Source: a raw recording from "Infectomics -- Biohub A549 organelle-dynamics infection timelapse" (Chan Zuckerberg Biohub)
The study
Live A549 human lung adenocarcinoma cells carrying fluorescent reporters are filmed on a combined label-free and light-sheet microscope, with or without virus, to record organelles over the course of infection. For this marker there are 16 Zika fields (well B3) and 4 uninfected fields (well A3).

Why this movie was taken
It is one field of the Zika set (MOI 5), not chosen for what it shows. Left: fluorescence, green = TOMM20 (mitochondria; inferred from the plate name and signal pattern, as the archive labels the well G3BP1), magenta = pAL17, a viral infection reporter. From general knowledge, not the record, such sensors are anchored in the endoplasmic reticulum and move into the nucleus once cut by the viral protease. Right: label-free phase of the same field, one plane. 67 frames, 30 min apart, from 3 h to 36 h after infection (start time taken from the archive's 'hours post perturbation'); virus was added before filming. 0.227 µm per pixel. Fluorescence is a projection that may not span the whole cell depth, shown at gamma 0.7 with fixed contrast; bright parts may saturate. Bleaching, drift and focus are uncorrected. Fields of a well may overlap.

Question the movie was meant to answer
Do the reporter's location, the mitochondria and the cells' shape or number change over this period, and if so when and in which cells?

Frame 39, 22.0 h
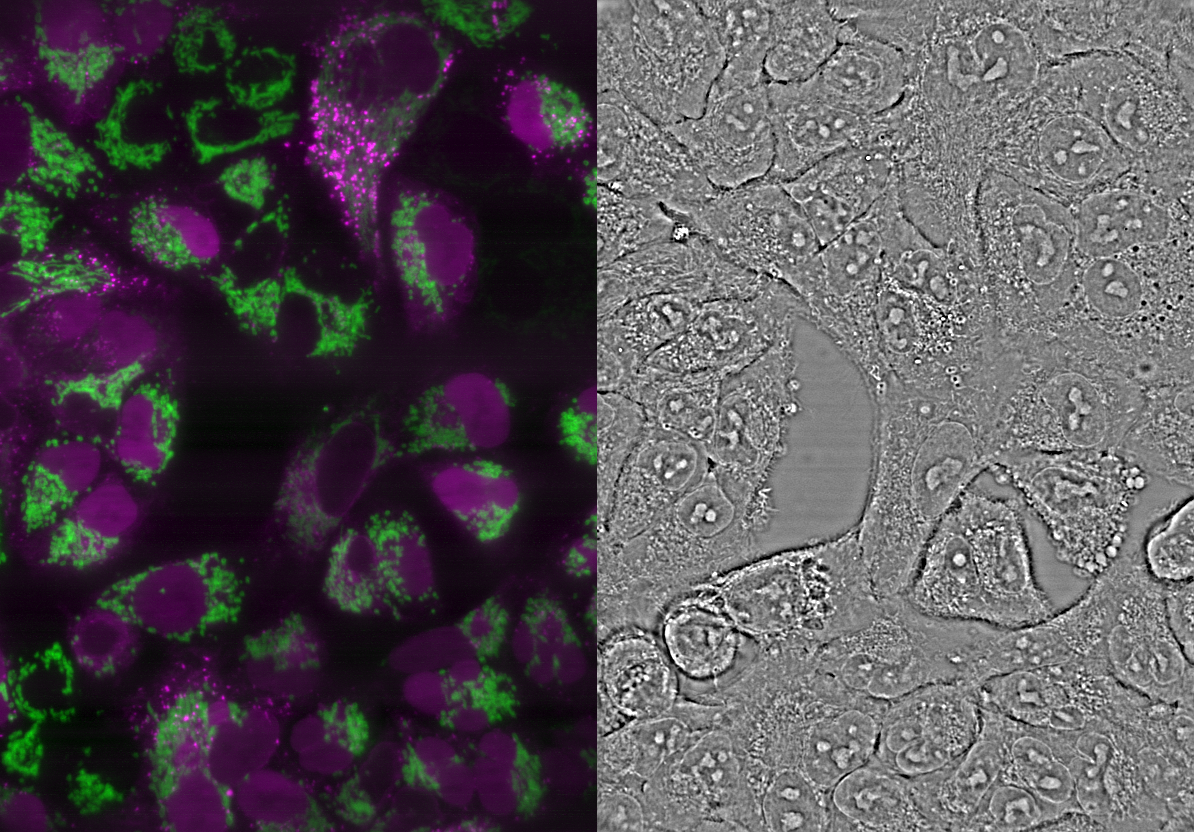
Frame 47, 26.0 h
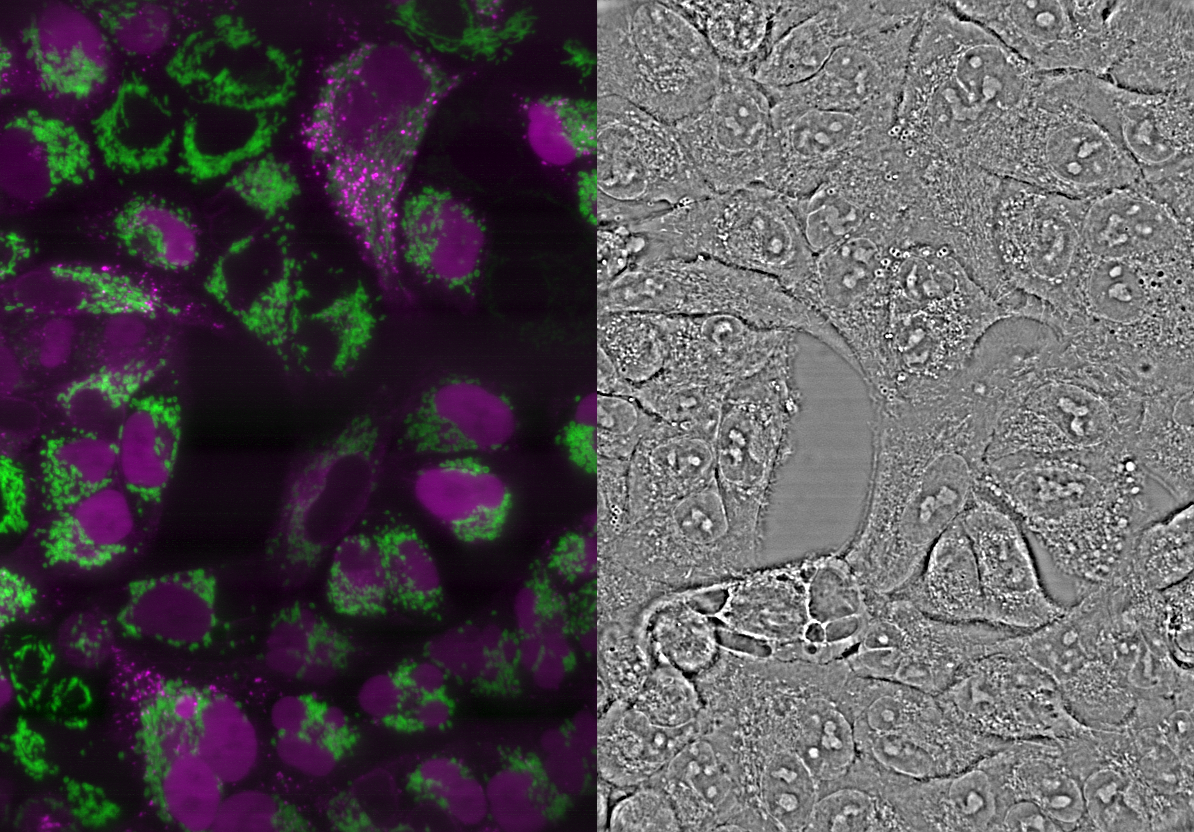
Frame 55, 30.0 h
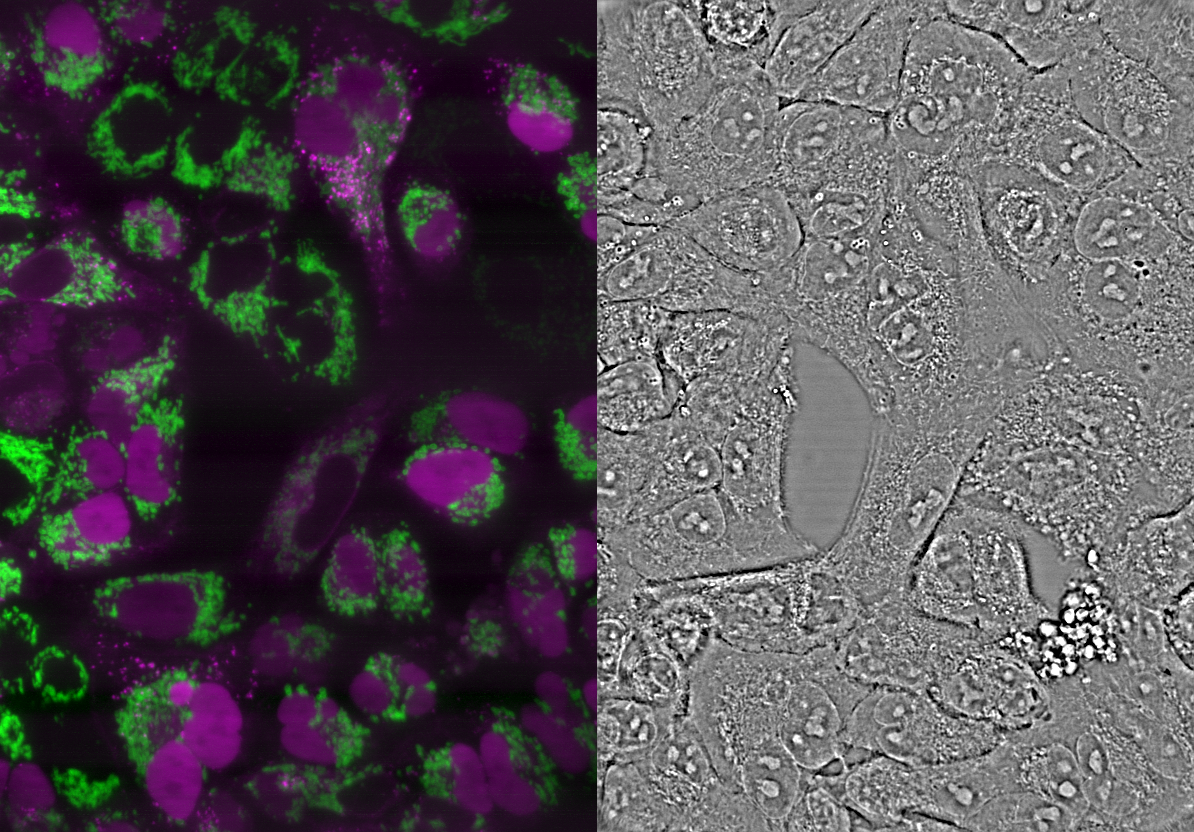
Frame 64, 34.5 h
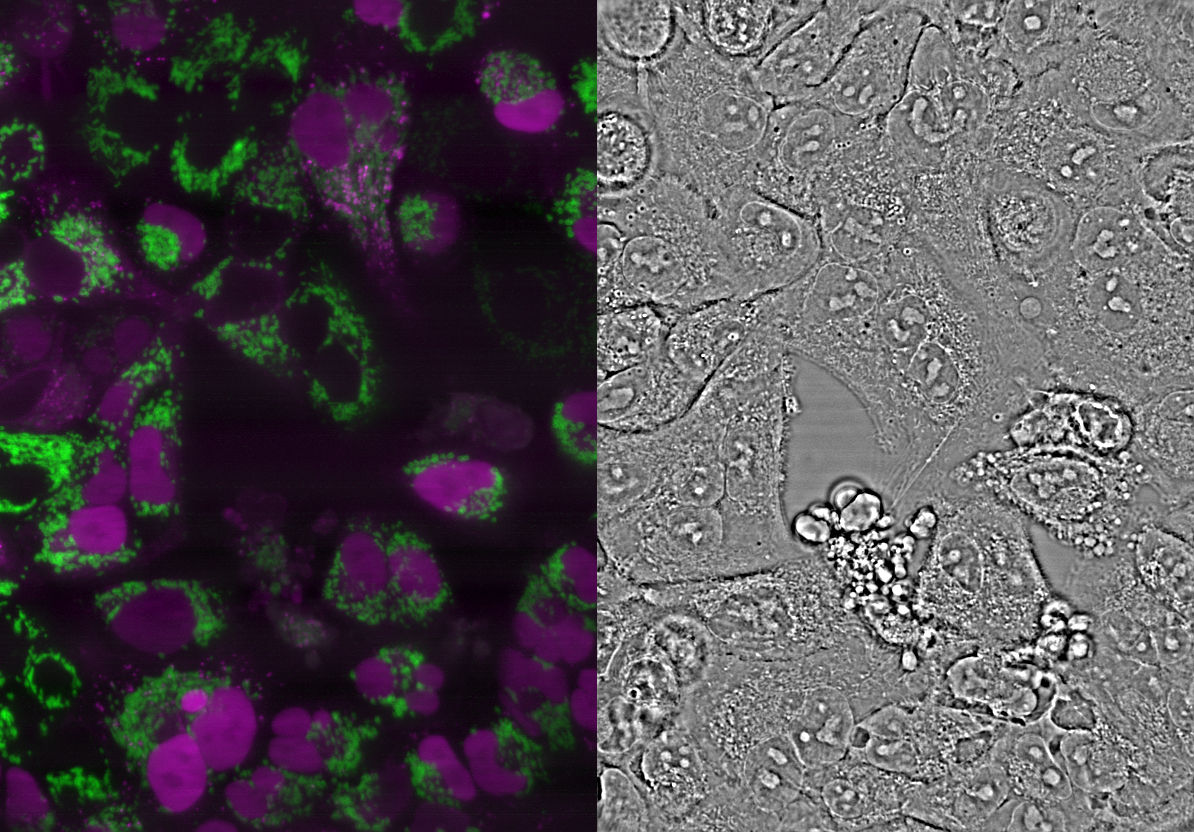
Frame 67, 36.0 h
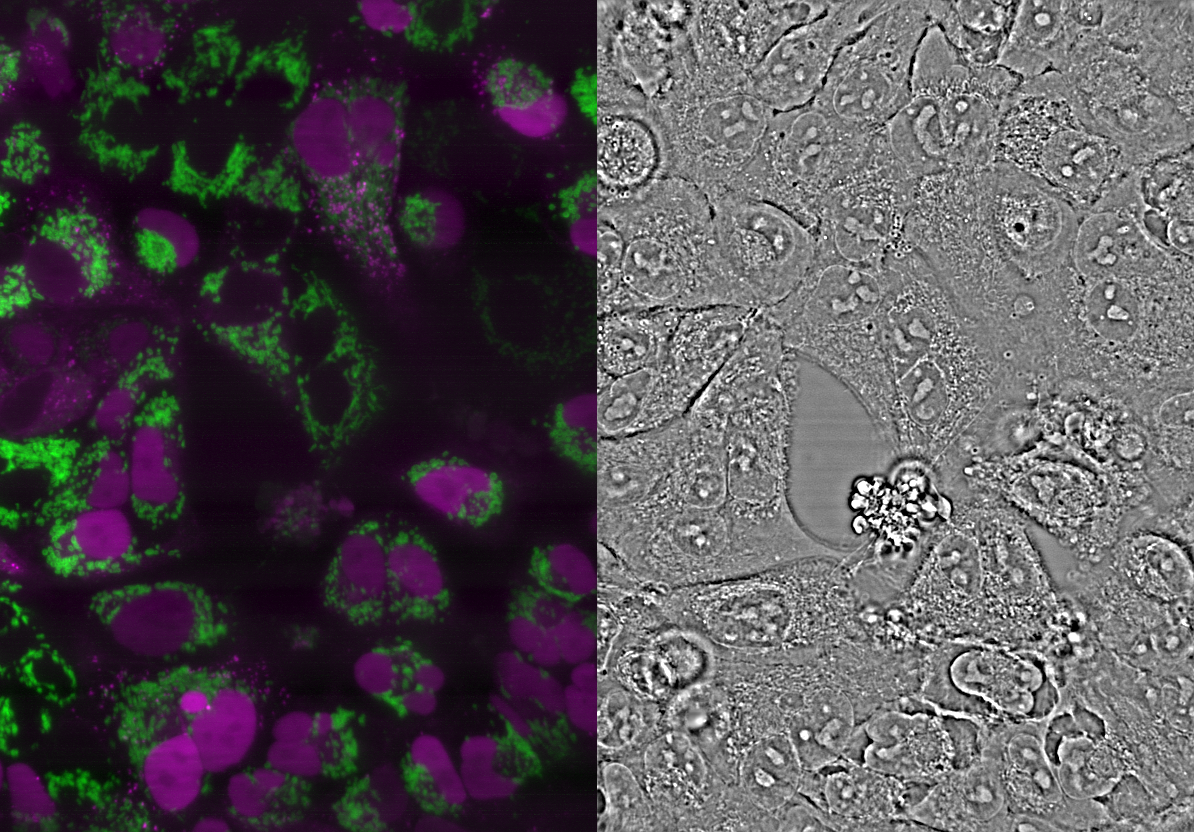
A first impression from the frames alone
Mitochondria collect into a compact juxtanuclear ball that indents a pAL17-filled nucleus, in two separate cells. In the upper-left cell, TOMM20-marked mitochondria lie beside the nucleus until about 24.5 h, surround and overlie it by 27.5-30 h, then condense from about 32 h into a tight ball in a nuclear hollow. The nucleus becomes a cap beside it. The small cell by the puncta-rich cell also gathers its mitochondria into a tight ring or ball over or beside its nucleus. Most other filled-nucleus cells keep scattered, granular mitochondria, so nuclear reporter alone does not explain this. Zika is known to build a one-sided juxtanuclear replication compartment with cytoskeletal rearrangement. Inference: mitochondria may be drawn to or caged around such a compartment, by dynein-driven clustering or loss of outward transport. Cell shrinkage before death is a simpler alternative.

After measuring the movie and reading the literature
Mitochondria ball up beside nucleus in two cells
In two Zika-exposed human lung cells that carried the infection signal in the nucleus, the mitochondria drew together over several hours into a compact ball against the nucleus, clearly dented in one of the two; whether the virus causes this was not tested, and uninfected cells also form compact mitochondrial clusters.

What decides the cause could not be tested: no viral, ER or cytoskeletal marker was filmed, no depth stack is available, and the one comparison of compact clusters between infected and uninfected fields did not separate them. The claim is therefore about two cells.

In 2 of 2 reported cells, both with reporter-filled nuclei, mitochondria drew into a compact ball against the nucleus. In cell A the area they spanned fell from 163-226 µm² at 22.5-24.5 h to 63 µm² at 36 h, with integrated signal conserved. In cell B it fell from 242 µm² at 27.5 h to 76 µm², but its integrated signal also more than halved, so fading or loss from the projection contributes. Label-free phase shows granules gathering in both.

The indentation is clear in only 1 of 2. Cell A's nucleus was concave by about 26 h and most concave at 29.5-32.5 h, before the tight ball, so the tight ball did not start the dent. Its mitochondria were already beside the nucleus, so they may still have helped. Cell B's dent is weaker and appears with compaction. A's final hollow is only 1.9 µm deep, shallower than some filled nuclei without a tight ball. A stays spread by eye, with a smooth organelle-poor rim; B rounds and shortens. A projection of a cell becoming taller could explain part of B. It is unlikely to explain A, given the flat rim, but a stack is needed.

Three further Zika movies gave no new tight ball; one overlaps the main field. All three show looser rings beside dented filled nuclei by eye, best in three cells of field 002000, without blind scoring. Two uninfected fields also contain one-sided clusters and rings, and one uninfected cell formed a ball while shrinking toward apparent death. The combined dent, ball and cleared rim was not noticed in controls, but control nuclear shape was not measurable.

The best guess, about even odds, is gathering at the known one-sided replication compartment. In A549 cells, mitochondria condense with asymmetric replication vesicles by 30 h, shown for West Nile virus, and Zika viroplasms make the nucleus bean-shaped in another line. The dynein idea is untested, and one live study found Zika compartment movement independent of microtubules. Stress or early death is the main rival, especially for B. What is new is small: a live time course of a largely known arrangement, with the hollow first in one cell.

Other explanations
1. General stress or pre-death perinuclear collapse: about 25%. For: a control cell in A_3_001000 forms a 50-65 µm² ball (f54-62), then is tiny and apparently dying; B gains a dark inclusion from f64, its reporter fades and its mitochondrial signal halves. Against: neither cell blebs by f67; A's hollow appears about 8-10 h before its tight ball.

2. Cell becomes taller or narrower, so a projection looks compact: about 12%, mostly for B. For: B's footprint shortens and rounds; no depth data. Against: A's flat rim in phase.

3. Ordinary one-sided A549 mitochondria: about 11%. For: detector hits 12 in 20 control frames against 23 in 30 Zika frames, the latter including repeat views of one overlapping field. Against: dented nucleus, tight ball and cleared rim together were not seen by eye in the two controls, but this was not scored blind.

4. Threshold, bleaching or focus artefact: about 2%. In A integrated signal is conserved and phase agrees; in B fading is real but the phase granules also gather.

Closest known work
Nearest: PMC13288479 (opened as passages). Same cell line, A549. West Nile and Zika replication vesicles cluster on one side of the nucleus at the microtubule-organising centre inside a vimentin cage; by 30 h most mitochondria have condensed and colocalise with them. Differs: fixed cells, and the mitochondrial panel (Fig. 3J, per caption) is West Nile only; the passages read do not describe nuclear shape.

PMC8699624 (opened as passages): Zika in SNB19 cells, toroidal or spherical viroplasm, nucleus concave and 'bean-like' by 24 h. Differs: ER and viral markers; no mitochondrial result in the passages matched.

PMC10754076 (opened as passages): live Zika ER clusters converge into 50-300 µm² perinuclear compartments, independent of microtubules and actin, which speaks against assuming dynein. Differs: ER, not mitochondria.

PMC13517270 (opened, word search only, no match for mitochondria). PMC8435300 and PMC11915877: abstracts only.

Left as new: a live time course of the mitochondria in two Zika-exposed A549 cells, with the hollow first in one.

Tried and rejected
Compact-cluster detector in five movies, ten frames each: finds both reported cells at f67 (positive control), but also 12 control hits in 20 frames against 23 in 30 Zika frames, and misses A at f54; not usable as an infection score.

Automatic nuclear solidity: field medians 0.82-0.93 in Zika fields; lobed and touching nuclei lower it; no control equivalent possible, so dents are not shown to be Zika-specific.

Early nuclear masks (A f30, B f30-36) include cytoplasmic reporter and were not used. Phase and green at 11-14 µm include neighbours and were not used.

Simple cell shrinkage: rejected for A by eye in phase, not rejected for B.

